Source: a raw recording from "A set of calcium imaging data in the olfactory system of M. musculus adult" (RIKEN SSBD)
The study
Two-photon GCaMP imaging in living adult mice, at several stages of the olfactory system, compares activity during nasal airflow and during odors at several dilutions.

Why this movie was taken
It is one trial of a concentration series with acetophenone, guaiacol and blank trials; this one is acetophenone 1:2700 (inferred from the file label). The mouse is tracheotomized, with artificial sniffing at one cycle per 0.6 s (inferred). The calcium sensor GCaMP3 reports mitral/tufted cells of the olfactory bulb, probably their dendrites in glomeruli (inferred). Both panels show the same 505 x 24 µm strip. Top, gray: fluorescence, fixed contrast, lightly smoothed. Bottom: dF/F against the mean of 48-53 s, blurred by 4 µm: black no change, red +30%, yellow +80%, white +150% or more, blue -25%, cyan -50%. There are 198 frames, 0.111 s apart, each the mean of 3 scans, from 48.0 to 69.8 s of a 73 s recording. Stimulus times are not recorded; odor onset at about 55 s is inferred from sampled trials of the series, and the offset is unknown. Motion and bleaching are not corrected and detector offset is not subtracted, so movement or drift can also appear as colour.

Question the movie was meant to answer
Does fluorescence along the strip change during an odor trial at this dilution, and if so where, when and in which direction?

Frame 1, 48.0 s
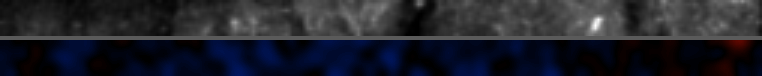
Mitral and tufted cells, the output neurons of the mouse olfactory bulb, are probably seen here through their apical dendrites, which branch into tufts inside glomeruli. Each glomerulus gathers axons from sensory neurons expressing the same odorant receptor. Glutamate from those axons depolarizes the tufts, calcium enters, and GCaMP3 brightens, while periglomerular and granule cells supply inhibition that can pull calcium below its resting level. Because nasal airflow alone can drive sensory neurons, artificial sniffing every 0.6 s may already impose a rhythm. The trial asks which glomeruli dilute acetophenone excites or suppresses on top of that rhythm.

About 7 s before the presumed odor onset, the cells look near baseline. Resting GCaMP3 fluorescence outlines broad patches of fine-textured neuropil, probably neighbouring glomeruli, separated by dark gaps that could be blood vessels or unlabelled tissue. One compact bright spot may be a small cell body or a thick dendrite. Much of the neuropil sits slightly below its 48–53 s mean, and a small patch near one end, beyond the bright spot, sits modestly above it. This could reflect sniff phase or spontaneous activity, but noise or slight tissue movement would look similar, so a single frame shows no clear response.

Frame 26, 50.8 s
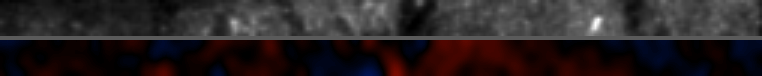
The mitral and tufted cells are still in their pre-odor state, but their dendrites already follow the artificial sniff. In two adjoining patches of neuropil, one holding small bright puncta and one next to the wide dark gap, calcium rises and falls together between about 10% below and 8% above the mean, with peaks about 0.6 s apart. Neuropil on the bright spot's side of the gap swings by only a few percent: it dips at 49.3 s while the patches across the gap sit slightly high, and is modestly raised by 50.8 s.

Airflow alone activates receptor neurons, partly through mechanosensation, and mitral and tufted cells inherit that rhythm (PMC7378796). Dendrites in one glomerulus share this input and are electrically coupled, so a patch should swing as a unit. Tissue movement is a weaker explanation, because the bright spot and the tissue beyond the next gap hardly change. Patches that differ in rhythm probably belong to glomeruli with different receptor types. Any odor response must exceed these swings.

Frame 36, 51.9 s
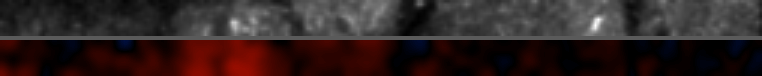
The mitral and tufted cell dendrites are still in the pre-odor period and keep following the sniff. The puncta-bearing patch falls to about 9% below its mean at 50.9-51.0 s, rises to 8% above at 51.2 s, falls again at 51.5 s and reaches about 15% above at 51.9 s, its highest so far. The patch next to the wide gap swings with it, turning slightly earlier, while neuropil on the bright spot's side stays within a few percent of baseline.

Airflow is probably driving receptor neurons to these two patches once per sniff. The falls of 15-17% take 0.2-0.3 s. GCaMP3 transients in beating heart cells fade in about 0.2 s (PMC4630588), so the falls do not require tissue movement, and the bright spot shows no matching change in brightness. With odor not expected until about 55 s, the larger rise at 51.9 s is best treated as variation between sniffs.

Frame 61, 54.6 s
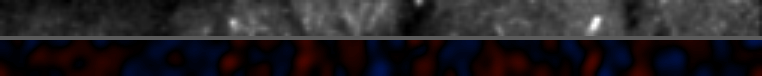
The mitral and tufted cell dendrites continue their sniff-paced swings, with no sustained odor response. The puncta-bearing patch peaks at 52.4, 53.1, 53.6 and 54.2-54.3 s and dips at 52.8, 53.3, 54.0 and 54.5 s, close to one cycle per 0.6 s. Its neighbour next to the wide gap swings with it, usually between 8% below and 10% above its mean. At 54.2 s neuropil across the gap joins by about 6-8%, while tissue beyond the next dark gap stays at baseline. By 54.6 s the rise has gone.

Shared airflow-driven input explains why these patches rise and fall together at the sniff rate. The tissue also makes one small sideways step of about 0.6 µm near 53.5 s and stays there, which explains the lasting raised edge beside the bright spot. A single step cannot produce the rhythm. Because the rise at 54.2 s is brief and no larger than the one at 51.9 s, it is probably another sniff-driven swing rather than early odor drive.

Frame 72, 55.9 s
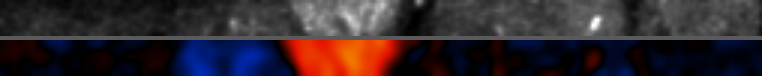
The mitral and tufted cell dendrites of one glomerulus now respond strongly, probably to acetophenone. The patch between the puncta-bearing neuropil and the wide dark gap is within a few percent of its mean at 55.6-55.8 s, yet about 40% above it one frame later, at 55.9 s, several times larger than any sniff-paced swing before it. The rise fills the patch and stops at its borders, as expected if sensory axons carrying one receptor type release glutamate onto a shared set of tufts. It follows the inferred odor onset by under a second, which fits odor delivery and the first effective sniff.

The neighbouring puncta-bearing patch sits about 11% below its mean, while neuropil across the gap stays at baseline. Until 55.6 s these two patches rose and fell together at the sniff rate, so their split argues against tissue movement. Interneurons recruited by the odor may be inhibiting the neighbour, but a trough was due in its sniff cycle and earlier troughs were nearly as deep, so suppression remains tentative unless it lasts.

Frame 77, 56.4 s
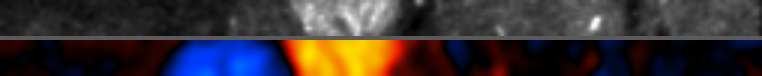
Two neighbouring groups of mitral and tufted cell dendrites are now driven in opposite directions, probably by acetophenone. The excited glomerulus climbs to about 60% above its mean at 56.0 s, eases to about 40% by 56.2-56.3 s, then rebounds to about 70% at 56.4 s. Such a ripple on a maintained rise is expected if each sniff brings a fresh pulse of odor and receptor axons release glutamate before the GCaMP3 signal has decayed; the timing fits the 0.6 s cycle already present before odor.

The puncta-bearing neighbour misses the sniff peak due near 56.0 s and instead sinks steadily to about 25% below its mean, and its puncta fade. It keeps falling whether the excited patch dips or rebounds, and it passes well below any earlier trough, so this is suppression rather than movement. Interneurons recruited by the odor may be cutting its airflow-driven activity, so calcium clears gradually; reduced sensory input is also possible. Across the gap, the neuropil's faint rise at 56.1-56.2 s, about 5%, largely fades, within baseline variability.

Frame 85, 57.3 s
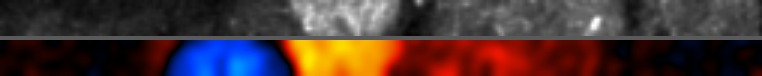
The excited glomerulus follows the sniff on top of a maintained response. Its mitral and tufted dendrites peak near 77% above their mean at 56.5 s, relax to about 40% by 56.9 s, climb back to nearly 80% by 57.1-57.2 s and begin to ease at 57.3 s. With the first peak at 56.0 s, the cycle is about 0.6 s, so each sniff probably delivers a new pulse of receptor-axon input before calcium has cleared.

The puncta-bearing neighbour stays about 25-30% below its mean and has lost almost all of its sniff rhythm. Its fall has levelled off, which favours sustained suppression over movement and fits ongoing inhibition or reduced input.

Across the gap, neuropil as far as the bright spot stays within about 7% of baseline until 57.2 s, then jumps to about 15-20% in one frame at 57.3 s, while tissue beyond stays at baseline. This exceeds its earlier swings and comes about 1.4 s after the excited glomerulus, so it is probably a weaker, later odor response that begins within one sniff.

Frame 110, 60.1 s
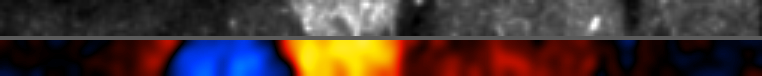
The mitral and tufted cell dendrites hold their opposing responses for a further 3 s, so odor drive continues with little adaptation so far. The excited glomerulus ripples every 0.6 s, between about 50% and 85% above its mean; its peaks stay level from 57.7 to 59.5 s, and the one at 60.1 s is slightly lower, near 76%. Its suppressed neighbour stays about 22-27% below its mean with only a few percent of ripple, as expected if inhibition or reduced input persists between sniffs.

Across the gap, neuropil as far as the bright spot remains raised, by roughly 10-24%, and peaks once per sniff about 0.2 s after the excited glomerulus. Its receptor input may therefore arrive later in each sniff. A blank trial at the same site shows this neuropil falling by about 5% over these seconds, so the rise is an odor response rather than baseline variability. A narrow margin of the dim tissue beyond the suppressed neighbour is also raised, by about 15%, while tissue beyond the next gap stays near baseline.

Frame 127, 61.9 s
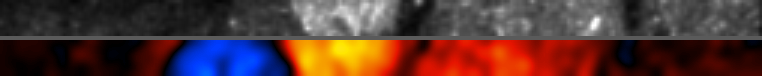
The mitral and tufted dendrites of the excited glomerulus are still driven once per sniff, but the response is beginning to weaken. Calcium peaks near 76%, 79%, 73% and 68% above the mean at 60.1, 60.7, 61.3 and 61.8 s, and the troughs between deepen from about 45% to 39%. Each inhalation probably renews receptor-axon glutamate release before GCaMP3 has decayed, while slow adaptation of receptor neurons or their terminals may reduce it. The suppressed neighbour holds about 21-26% below its mean, with only a faint ripple, so movement shared by the two patches is an unlikely cause.

Across the gap, neuropil as far as the bright spot is weakly raised, by about 7-18%, and peaks about 0.2 s after the excited glomerulus in each cycle, which supports a later sniff phase. At 61.9 s it rises further, to about 25-30%, on the way into the peak due next. Tissue beyond the next gap lifts by about 6%, so this could be a stronger sniff response or a slight focus change. One such rise does not show that the odor has ended.

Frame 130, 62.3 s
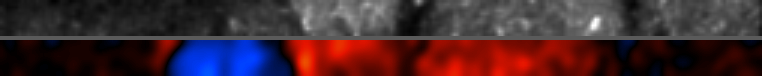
The excited glomerulus is losing its drive: calcium in its mitral and tufted dendrites falls from about 65% above their mean at 61.9 s to roughly 22% by 62.3 s. A trough is due at this point in the sniff cycle, but earlier troughs stopped near 40-45%. The last sniff pulse was also smaller, so receptor axons are probably releasing less glutamate as odor leaves the nose. The fall over 0.4 s is compatible with GCaMP3 decay once input weakens. The tufts dim in place, more beside the dark gap than beside the suppressed neighbour, so a simple sideways shift is unlikely. Whether the next peak, expected near 62.5 s, appears will test whether odor has ended.

The neighbour rises briefly to about 16% below its mean at 62.1 s and sinks back to about 21% below, so its suppression may be loosening but has not lifted. Across the gap, neuropil reaches its largest rise, about 30%, at 62.1 s and eases to about 20% by 62.3 s, again peaking after the excited glomerulus.

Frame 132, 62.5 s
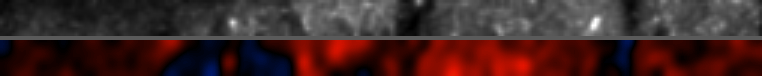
Odor drive has probably ended, because both opposing responses are now collapsing. The excited glomerulus misses the sniff peak due near 62.5 s: calcium in its mitral and tufted dendrites slides from about 22% above their mean to 12%, so receptor axons probably released little glutamate on this sniff.

The neighbour is meanwhile released from suppression. Its dendrites climb from about 21% below their mean at 62.3 s to nearly level with it by 62.5 s, and the puncta brighten first and slightly overshoot. This is much faster than the gradual fall at onset, as expected if calcium enters quickly once inhibition lifts or airflow-driven input returns, whereas the fall had to wait for calcium and GCaMP3 to clear.

Across the gap, neuropil is still about 15% raised but has halved from its peak at 62.1 s, and tissue beyond the next gap lifts to about 8%. This wider lift could be weak post-odor excitation or a slight focus change; either could add a little to the neighbour's much larger recovery.

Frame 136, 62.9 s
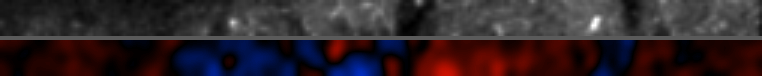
The formerly excited glomerulus has lost its odor drive and returns to baseline. Calcium in its mitral and tufted dendrites keeps falling after the missed peak, and by 62.9 s the patch averages about 2% below its mean: roughly half is slightly below, by up to 14%, and one small area stays about 10-15% above. The decline follows a smooth course, as expected if release has stopped and calcium and GCaMP3 are clearing. The patchiness suggests that individual tufts clear at different rates.

The neighbour's release is not a settled recovery: it rises about 7% above its mean at 62.6-62.7 s, puncta most, then dips to about 6% below by 62.9 s. That is the size of its swings before odor, so airflow-driven input may be returning, though inhibition may also be lingering.

Across the gap, neuropil rises again at 62.7 s, to about 25% near the gap and 16% farther away, and eases to about 13% and 7%, outlasting the main response. It falls together with the neighbour, as shared sniff input would predict.

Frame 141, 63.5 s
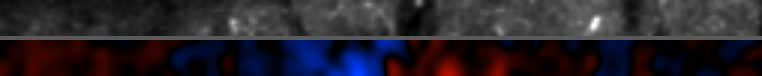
The neighbour released from suppression now follows the sniff again, while the formerly excited glomerulus sinks into an undershoot. Dendrites in the puncta-bearing neighbour climb from about 6% below their mean at 62.9 s to 12% above by 63.3 s, puncta most, then fall slightly below it by 63.5 s. With the 62.6-62.7 s peak, this gives two swings about 0.6 s apart and as large as those before odor, so airflow-driven input has returned, and the 62.9 s dip was a sniff trough rather than lingering inhibition.

The formerly excited glomerulus does not join these swings. Its small raised area fades and the patch sinks to about 10% below its mean, with parts near 20% below, so shared movement does not explain it. Its tufts may be held down by residual inhibition, after-hyperpolarization or receptor axons weakened by the odor.

Across the gap, neuropil rises slightly near 63.3 s, mostly near the gap, and falls to about 2-6% by 63.5 s, so its excitation is ending.

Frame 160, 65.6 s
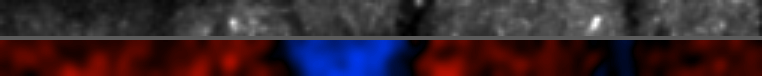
The formerly excited glomerulus settles into a deeper, more uniform undershoot while its neighbour resumes following the sniff. The last near-baseline area among its mitral and tufted dendrites fills in by about 64.6 s, and by 65.3-65.6 s nearly the whole patch sits about 15-20% below its mean. At nearly 3 s, this outlasts the decay of its GCaMP3 signal, which took about half a second, so the tufts have probably lost ongoing calcium entry that airflow or spontaneous activity supplied before odor. Receptor axons weakened by the odor, lingering inhibition or after-hyperpolarization could each do this. A ripple of a few percent remains, much smaller than before odor.

The puncta-bearing neighbour rises about 10-14% above its mean at 63.8, 64.5, 65.0 and 65.6 s and dips about 5% below between, one cycle per 0.6 s. Neuropil across the gap has largely returned to baseline and swings weakly with it, as does dimmer tissue beyond the neighbour, so airflow drive is shared while the undershoot persists through it.

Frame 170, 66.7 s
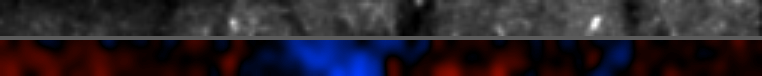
The formerly excited glomerulus stays in its undershoot about 4 s after odor drive probably ended. Its mitral and tufted dendrites remain about 17-21% below their mean through 66.5 s, with only a few percent of sniff-paced ripple. By 66.7 s the patch eases to about 15% below, most on the side nearest the wide dark gap. This could be the start of recovery as receptor axons regain strength or inhibition wanes, but one partial rise could equally be the shallow phase of the ripple.

The puncta-bearing neighbour keeps swinging. It dips to about 5% below its mean at 65.9 and 66.6 s and rises to 10% above between, a spacing that fits airflow-driven input at the sniff rate. Its falls take about 0.3 s, as they did before odor and within reach of GCaMP3 decay, so they need no tissue movement.

Across the gap, neuropil swings weakly around a level a few percent above baseline, and its few persistent raised spots probably reflect the slight lasting displacement of fine processes more than odor excitation.

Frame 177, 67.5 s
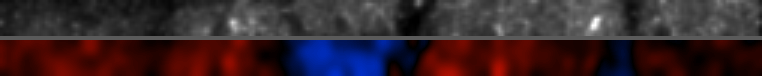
The formerly excited glomerulus is still in its undershoot, but its mitral and tufted dendrites ripple weakly with the sniff. The lightening near the dark gap at 66.7 s was not lasting recovery: the patch deepens again to about 18-19% below its mean by 67.0 s, then eases to about 11% below at 67.3 s and stays near 12-14% through 67.5 s. The two shallow moments are 0.6 s apart, so weak airflow input probably still reaches these tufts.

The puncta-bearing neighbour and the neuropil across the gap swing at the same rate but slightly later: the neighbour dips to about 7% below its mean at 67.1 s and peaks about 10% above at 67.5 s, some 0.1-0.2 s after the glomerulus turns. Receptor neurons of different types can reach their peak at different times in the sniff, so a modest phase lag is expected. Dimmer tissue beyond the neighbour also joins these rises, reaching about 10%. Such widespread swings fit shared airflow drive, not a renewed odor response.

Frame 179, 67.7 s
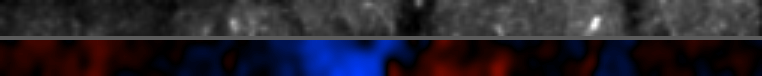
The mitral and tufted cell dendrites along most of the strip lose calcium signal together, as expected in a trough of the sniff cycle. The puncta-bearing neighbour falls from about 10% above its mean at 67.5 s to 2% below by 67.7 s, with the puncta staying near or just above it. The formerly excited glomerulus sinks back from about 12-14% to 17% below, so its easing at 67.3-67.5 s was again not lasting recovery. Its undershoot now reaches about 5 s after the probable end of odor drive.

Across the gap, neuropil also eases, staying about 6% raised near the gap but returning to baseline toward the bright spot. Less airflow-driven receptor input could lower them all. The neighbour's drop, about 12% of its mean within 0.2 s, follows the same time course as its earlier sniff-paced falls, so calcium clearance can account for it without a focus change.

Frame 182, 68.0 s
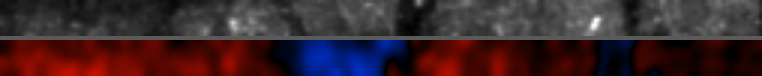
The mitral and tufted cell dendrites rise together out of the sniff trough, probably as the next inhalation renews airflow-driven receptor input. The puncta-bearing neighbour climbs from about 2% below its mean at 67.7-67.8 s to 11% above by 68.0 s. The dimmer tissue beyond it reaches about 14%, and neuropil across the gap about 12% near the gap and 6% toward the bright spot. This comes about 0.6 s after the rise at 67.4-67.5 s, as one sniff per cycle predicts.

The formerly excited glomerulus joins only weakly: its undershoot eases from about 17% to 11% below its mean, shallowest at 67.9 s, one frame before the neighbour peaks. With the easings at 66.7 and 67.3 s, this makes three about 0.6 s apart, strengthening the case for a sniff-locked ripple on a lasting undershoot. Weakened receptor axons or residual inhibition could keep its tufts low. The rise gives no sign of renewed odor drive.

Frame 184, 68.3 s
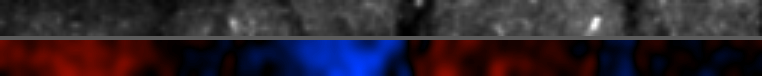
The mitral and tufted dendrites enter another sniff trough, about 0.6 s after the one at 67.7 s, so airflow probably still paces their baseline calcium. The puncta-bearing neighbour drops from about 11% above its mean at 68.0 s to 1% below by 68.3 s, with its puncta again least affected. The formerly excited glomerulus deepens with it, from about 13% to 18% below its mean, lowest in the half toward the wide dark gap. Its undershoot therefore persists almost 6 s after the probable end of odor drive, as expected if receptor axons remain weakened or inhibition lingers.

The fall is not shared equally. Across the gap, neuropil eases only slightly, and the dim tissue beyond the neighbour stays about 11% raised. Both trail the neighbour by a few hundredths of a second in the sniff rhythm, and the dim tissue has also drifted up by several percent since before odor, so later phase plus slow drift could explain this.

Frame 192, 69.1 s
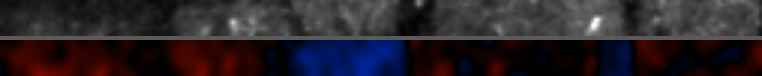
The puncta-bearing neighbour completes another sniff cycle while the formerly excited glomerulus keeps its undershoot. The neighbour's mitral and tufted dendrites bottom out near 6% below their mean at 68.4 s, rise to about 10% above at 68.7 s, fall to 5% below by 68.9 s and return to 6% above at 69.1 s. The two troughs, about 0.6 s apart, fit airflow-driven input. The fall after 68.7 s takes two equal steps over 0.2 s, in line with earlier sniff-paced falls.

The formerly excited glomerulus ripples below baseline, easing to about 14% below at 68.5 s, deepening to 19% at 68.8-68.9 s and easing to 10% by 69.1 s. It reaches its shallowest point about 0.2 s before the neighbour's 68.7 s peak, a slightly earlier sniff phase that fits the preceding cycles. Recovery cannot yet be told from another shallow phase.

Across the gap, neuropil raised by about 7-13% at 68.7 s falls to near baseline by 69.0-69.1 s.

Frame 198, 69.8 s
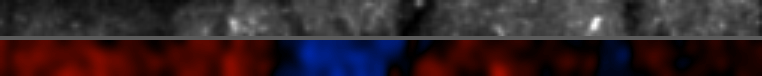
The formerly excited glomerulus ends the movie still in its undershoot, about 7 s after odor drive probably ended. Its mitral and tufted dendrites sink from about 10% below their mean at 69.1 s to 17% at 69.5 s, then ease to about 9-11% by 69.7-69.8 s, so the sniff ripple continues. Averaged over each sniff, the undershoot was deepest, near 19%, around 65.5-66.5 s and is now about 14% or less, so a slow recovery has probably begun. Weakened receptor axons or residual inhibition could keep calcium low. Bleaching is unlikely, since neighbouring neuropil has not dimmed and this patch stays level in a blank trial.

The puncta-bearing neighbour peaks 12% above its mean at 69.2 s, dips 3% below by 69.6 s and returns to 10% by 69.8 s, again one 0.6 s cycle, with the glomerulus turning upward slightly earlier. Neuropil across the gap swings weakly with the neighbour, while dim tissue beyond it stays raised through the trough, so slow drift may add to its signal.

Dilute acetophenone thus probably excited one glomerulus and suppressed its neighbour; a blank trial at this site shows neither response.

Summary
Receptor axons carrying one odorant receptor type converge on each glomerulus of the olfactory bulb and release glutamate onto mitral and tufted cell dendrites. Calcium then enters and GCaMP3 brightens, while local interneurons can oppose this. From 48 to 55.6 s, before odor, two adjoining patches already swung together by about 7-8% either side of baseline once per 0.6 s sniff, as airflow-driven input predicts. By 55.9 s one patch was excited, reaching nearly 80% above its mean by 56.5 s. It then rippled with the sniff between roughly 40% and 85%, weakening modestly after 60 s. Its puncta-bearing neighbour sank about 25% below its mean, lost nearly all its sniff rhythm and stayed there. Neuropil across the dark gap rose weakly from 57.3 s, usually by 10-25%. Around 62.3-62.6 s drive collapsed and the neighbour recovered, resuming full-sized sniff swings. The formerly excited glomerulus fell 15-20% below its mean and was still 9-17% below in the last half second, rippling weakly.

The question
Yes: fluorescence changes, and the movie answers where, when and in which direction. One glomerulus brightens from 55.9 to about 62.5 s, then undershoots; its neighbour dims from about 56 to 62.5 s; neuropil across the gap brightens weakly and later. The 48.0 s frame shows baseline, 56.4 s the opposing responses, 62.5 s their collapse, and 67.5 and 69.8 s the undershoot. A blank trial at the same site keeps the sniff swings but shows no such excitation; there the neighbour and the neuropil across the gap fall by only about 5-7% from 55.5 to 61.7 s, perhaps from a change in airflow. At 1:100 the same patch is excited, the same neighbour suppressed to a similar depth, and the neuropil across the gap rises more. This supports attribution to acetophenone, though stimulus times are unrecorded and each condition was compared in one trial.

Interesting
First, suppression nearly abolishes the neighbour's airflow-driven rhythm, then lifts within about 0.3 s. Guaiacol excites this same patch, so it can respond. Interneurons may be silencing it, or acetophenone may reduce its sensory input. I am confident of the suppression, but not of its cause. Imaging receptor axon terminals and blocking GABA receptors locally would separate these.

Second, the excited glomerulus undershoots for about 7 s with about a third of its pre-odor sniff ripple. Its receptor axons may be depressed or adapted, or inhibition may linger. I am fairly confident that this is not bleaching or drift: the patch stays level in the blank, and the neighbour undershoots similarly after guaiacol excites it. At 1:100, however, the excitation instead outlasts the odor period. A brief test odor during the undershoot, with receptor axons imaged, would help.

Third, neuropil across the gap peaked about 0.2 s after the excited glomerulus during odor, but only about 0.07 s after it before odor, suggesting that odor shifts regions to different sniff phases. My confidence is moderate, because frames are 0.11 s apart and sniff timing is unrecorded. Recording sniffs, imaging faster and repeating trials would test whether the phase is reproducible.

